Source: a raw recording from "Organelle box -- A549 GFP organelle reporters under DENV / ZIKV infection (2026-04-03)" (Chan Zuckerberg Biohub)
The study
Live human lung adenocarcinoma cells (A549), each well carrying one GFP-tagged organelle marker, were imaged in 3D on a spinning-disk confocal every 6 h in two uninfected wells, one Dengue-virus well and one Zika-virus well.

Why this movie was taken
It is one field of an uninfected control (well A2), one of 16 control fields for this marker in two wells, to set beside 9 Dengue and 9 Zika fields. Nobody chose it for what it shows. Left: GFP-tagged NCLN, a marker for endoplasmic reticulum, as a maximum projection that may not span the cells' whole depth; gamma 0.7, fixed contrast, brightest parts can saturate. Right: label-free phase of the same field, one plane, reconstructed from brightfield. 0.352 µm per pixel. Only 4 frames, at 0, 6, 12 and 18 h after the first; no virus here, and in infected wells filming began a few hours after virus was added. Cells can move, divide or detach unseen between frames. No correction for bleaching, drift or focus. No nuclear or infection channel is shown. Fields of one well may overlap and are not independent replicates.

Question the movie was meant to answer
Without virus, what do the ER marker's distribution and brightness, and the cells' shape, number and arrangement, do over 18 h, as a baseline for the infected wells?

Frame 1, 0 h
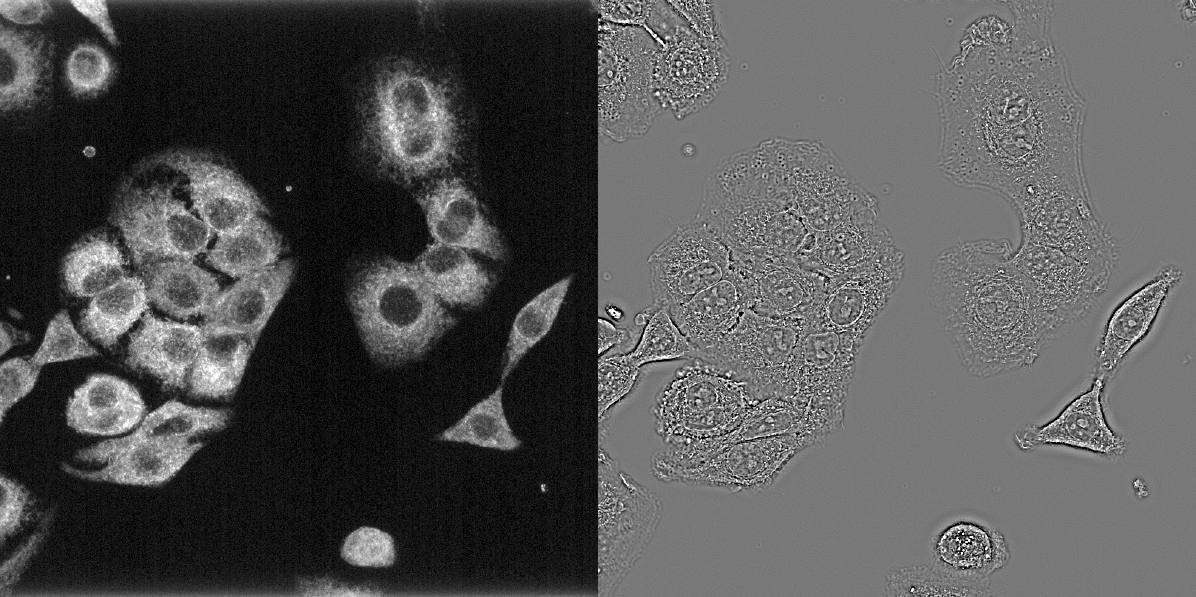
These A549 cells are epithelial, growing in islands held together by cell-cell contacts and spreading thin lamellae where they have free edge. Their GFP tag is on nicalin (NCLN), an ER membrane protein that, in other work, partners with NOMO and TMEM147 at the translocon, where ribosomes insert multi-spanning proteins into the membrane (PMC7505659). The tag therefore reports ER distribution, including the nuclear envelope, which is continuous with it. Dengue and Zika viruses remodel ER membranes into replication sites, so these uninfected cells show how much ER and cell shape vary without virus.

At this first time point the ER looks intact: NCLN fills the cytoplasm as a fine mesh, is densest around nuclei, often rims them, and leaves their interiors dim. It thins outward; in the large flat cell of the looser chain, dense ER ends about 12 µm inside the free edge seen in phase, and only sparse grains of signal go on to within about 5 µm of it. That cell holds two nuclear profiles in one perinuclear ER mass, so it is probably binucleate, although overlapping cells are possible. About a dozen cells pack the main island, with narrow NCLN-poor seams between some of them. Low in the island, a bright compact cell with a blebbing rim also holds two nuclear profiles; it may be binucleate or a pair just out of mitosis. Two slender cells, joined tip to tip, lie apart. An isolated compact cell has bright NCLN without a clear nuclear void; it could be entering division, poorly attached or unwell. Brightness also varies between neighbours, probably partly through thickness.

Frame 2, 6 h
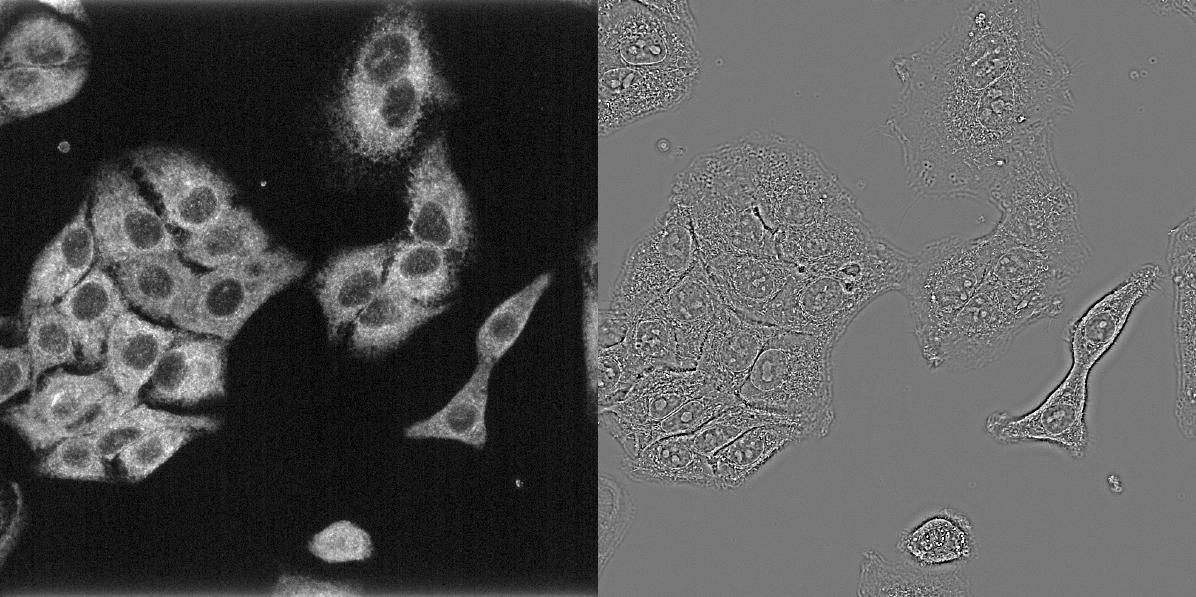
The cells have moved, spread and probably multiplied, while the ER keeps its layout: NCLN still forms a mesh densest around dim nuclei. The island has tightened as the compact cell low in it flattened against its neighbours and the cells to its left joined. That flattened region still holds two nuclei side by side with no NCLN-poor seam between them. An island-edge cell now extends a pointed lamella that, in phase, appears to touch the chain; detectable NCLN leaves a gap of about 3–4 µm at this contact, so the ER is sparse or absent in the outermost lamella.

In the chain, two smaller cells sit side by side where one large cell with a big nucleus lay, probably daughters of an unseen division. The island's lower edge also has an extra nucleus, from division or migration. The two nuclei in the large chain cell still share one ER mass, supporting binucleation, and they are crisper than before, perhaps because the cell flattened, though a shifted projection depth could do the same. The isolated compact cell remains single and bright, which argues against mitosis, normally about an hour long. It has spread by about a tenth while its mean NCLN signal fell by about 5% and its summed signal did not fall, so the same amount of marker now appears to lie over a larger area.

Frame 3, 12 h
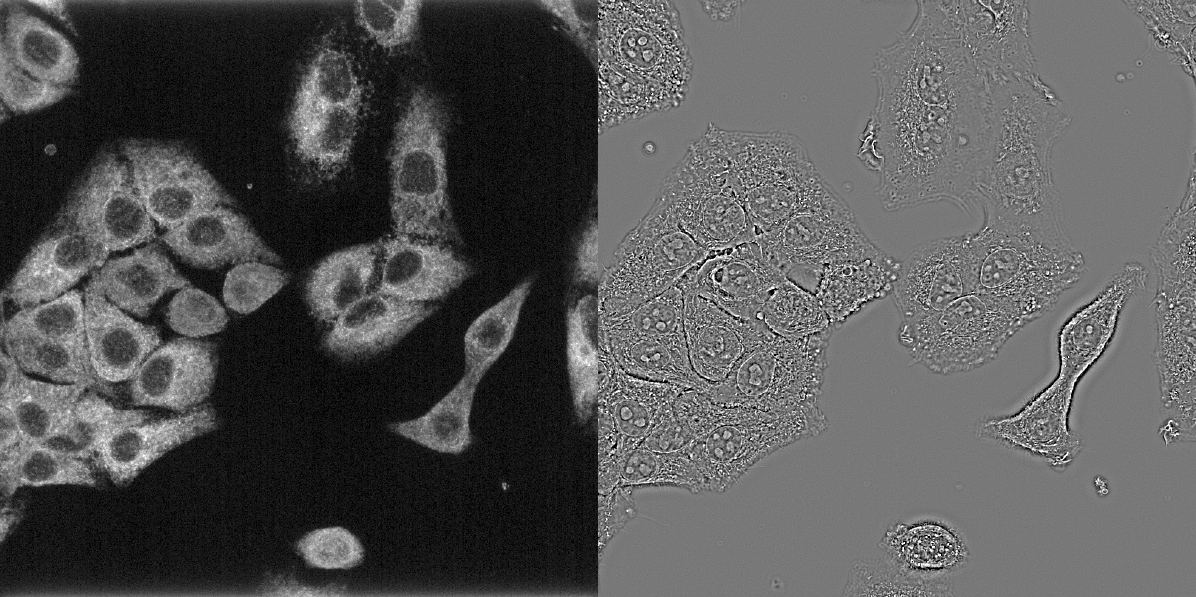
The island-edge cell that reached toward the chain has probably divided: two compact, equal-sized cells of about 190 µm² each now sit side by side where its single nucleus and broad cytoplasm lay at 6 h. Mitosis itself fell between frames. NCLN fills both almost evenly to a sharp outline, with faint nuclear voids, as expected if ER overlies small nuclei in daughters not yet respread; the outer one still blebs in phase. They are no brighter than their island neighbours, so rounding up has not by itself raised the signal in this projection. Two neighbours rounding up is an alternative. A gap has opened beside them, though the outer cell still meets the chain in phase.

The binucleate cell has crawled about 19 µm toward the island after allowing for the shift of the whole field, its two nuclei again within one ER mass fringed by frayed peripheral ER. Its elongated neighbour has extended alongside it. Another cell has entered from above, its nuclear region crossed by an NCLN-positive line, either two touching nuclei or a folded envelope; because it too may have paired nuclei, the binucleate cell's identity across this gap is likely rather than certain. The slender pair stays joined, with NCLN continuing through the neck, so either close contact or a lasting cytoplasmic bridge is possible. The isolated compact cell remains undivided and now shows a hint of a nuclear void, further weakening mitosis. The perinuclear mesh persists, but mean NCLN signal over the cells has slipped about 11% since 0 h. In the slender pair and the isolated cell summed signal is maintained as area grows, so spreading can account for their dimming.

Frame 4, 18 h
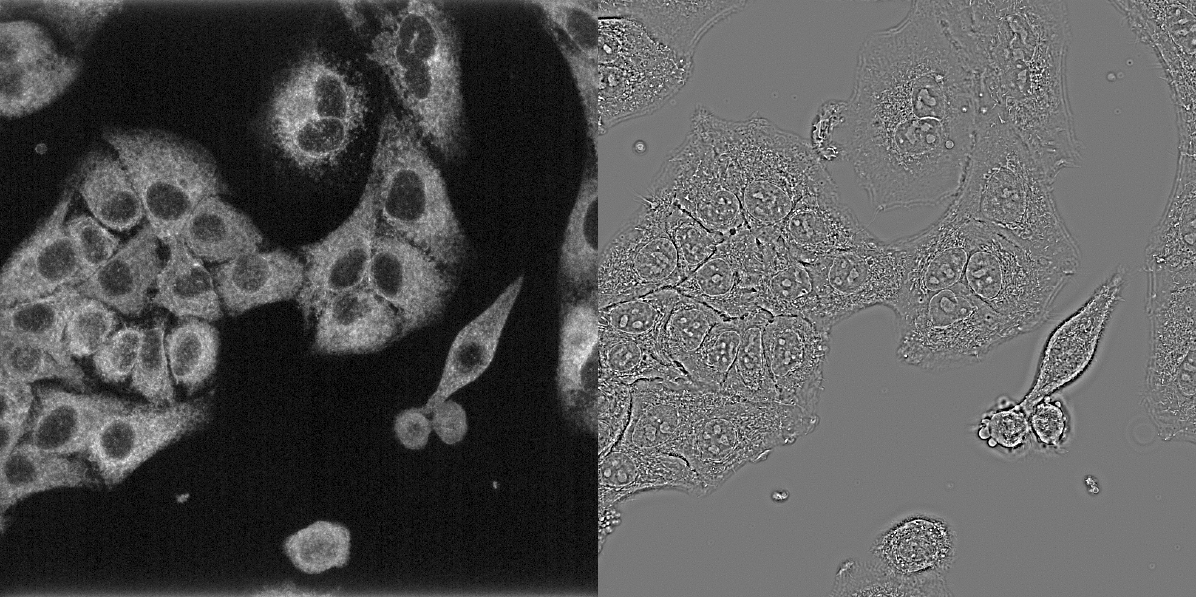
The lower cell of the slender pair has just divided: two small rounded cells of about 130 µm² each sit where it lay, apparently still linked by a narrow NCLN-positive neck, their surfaces blebbing in phase as daughters often do before respreading. NCLN fills both to a sharp edge, with at most a faint central dimming in one. Blebbing could also mean distress, but two equal bodies with intact ER signal favour division. They are slightly dimmer than their partner, so compact shape alone does not brighten the marker here. The partner is still spindle-shaped with one interphase nucleus and touches them by a thin tail. This weakens the idea of a lasting open bridge, because in other work nuclei sharing cytoplasm tend to enter mitosis together.

The two compact island-edge cells have respread, each with a clear nucleus, as expected of daughters, and the outer one now joins island to chain. Deeper in the island, four small cells occupy space held by about two, probably after unseen divisions. The binucleate cell's paired nuclei lie pressed together, each rimmed by NCLN. The cell that entered from above is now in view and also has two touching nuclear lobes or nuclei, with an NCLN streak inside the upper one, probably an infolding of the nuclear envelope. The isolated compact cell has spread by nearly a fifth in this interval, and by about 45% since 0 h, and shows a clearer nuclear void without dividing. Without virus, then, these cells proliferate, spread and rearrange while keeping perinuclear ER. Mean NCLN signal over the cells is now about 18% below 0 h; the isolated cell's mean fell by about a quarter while its summed signal did not, so spreading, more than loss of marker, probably explains its dimming.

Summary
These A549 cells live as contact-bound islands and scattered cells, spreading lamellae, crawling and dividing while the ER, marked by NCLN, stays organised around each nucleus. At 0 h NCLN forms a mesh densest near nuclei and thinning outward, and seams separate some island cells. By 6 h the island has tightened, a large chain cell has probably given two daughters, and an island-edge cell has reached toward the chain. By 12 h that cell has probably divided into two compact cells nearly filled by NCLN. The binucleate cell has crawled about 19 µm toward the island, beyond the common shift of the field. By 18 h the edge pair has respread with clear nuclei, linking island to chain, more small cells pack the island, and one slender cell has just divided. In probable daughters NCLN thus fills a compact body, and respreading restores the perinuclear mesh. No mitosis was caught directly, so the divisions are inferred from before-and-after shapes.

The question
The movie answers partly. All four frames show NCLN retaining a perinuclear mesh. Its mean signal over the cells drifts down by about 18% in 18 h, and the brightest parts fall more. Three other control fields, from both wells, also fall, by about 5 to 25%. In the isolated compact cell the mean falls by about a quarter while area grows about 45% and summed signal does not fall, so spreading probably explains much of the drift; bleaching, focus or expression could add to it elsewhere. Infected wells should therefore be compared at matched times and cell areas. Compact shape alone does not predict brightness: the isolated compact cell is bright, but the rounded daughters are no brighter than neighbours, perhaps because the projection misses part of their depth. Cells remain mostly spread, apart from probable daughters (12 and 18 h), one compact island cell at 0 h and one isolated compact cell that slowly spreads. Local number rises through probable divisions (0–6, 6–12 and 12–18 h), and island and chain are clearly joined by 18 h. Field-wide growth is uncertain because cells cross the edges and the field shifts by 3 to 9 µm per interval. One field, without lineage, cannot define the control range.

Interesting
First, paired nuclei occur without virus. The large chain cell has two in one ER mass and most likely keeps them through 18 h while crawling; the cell entering from above has two touching nuclei or lobes, and other control fields hold similar cells. Failed cytokinesis or fusion could explain them. Binucleation is likely, its origin unknown, and identity across 6-h gaps not certain. Membrane and nuclear labels with minute-scale imaging would test this. p21 staining would test for arrest: in A549 cells forced cytokinesis failure activates p53 (PMC5287111), though fibroblasts can cycle after gentle failure (PMC554097).

Second, the slender cells stay attached for at least 12 h, then only one divides. They could be sisters with unequal cell-cycle timing or unrelated neighbours. The division is likely, kinship speculative. Lineage imaging with a cell-cycle reporter would decide, and photoactivated cytosolic GFP would detect an open bridge.

Third, dense NCLN ends well inside the lamella of the binucleate cell, but sparse grains continue outward, to within about 5 µm of the free edge at 0 and 12 h and about 13 µm at 6 h. The ER therefore thins across the lamella rather than stopping at one boundary. Sparse tubules, the thinness of the lamella, or a preference of NCLN for perinuclear ER could each explain this. High-resolution imaging with a luminal ER marker, microtubules and a cytosolic volume dye would separate these.

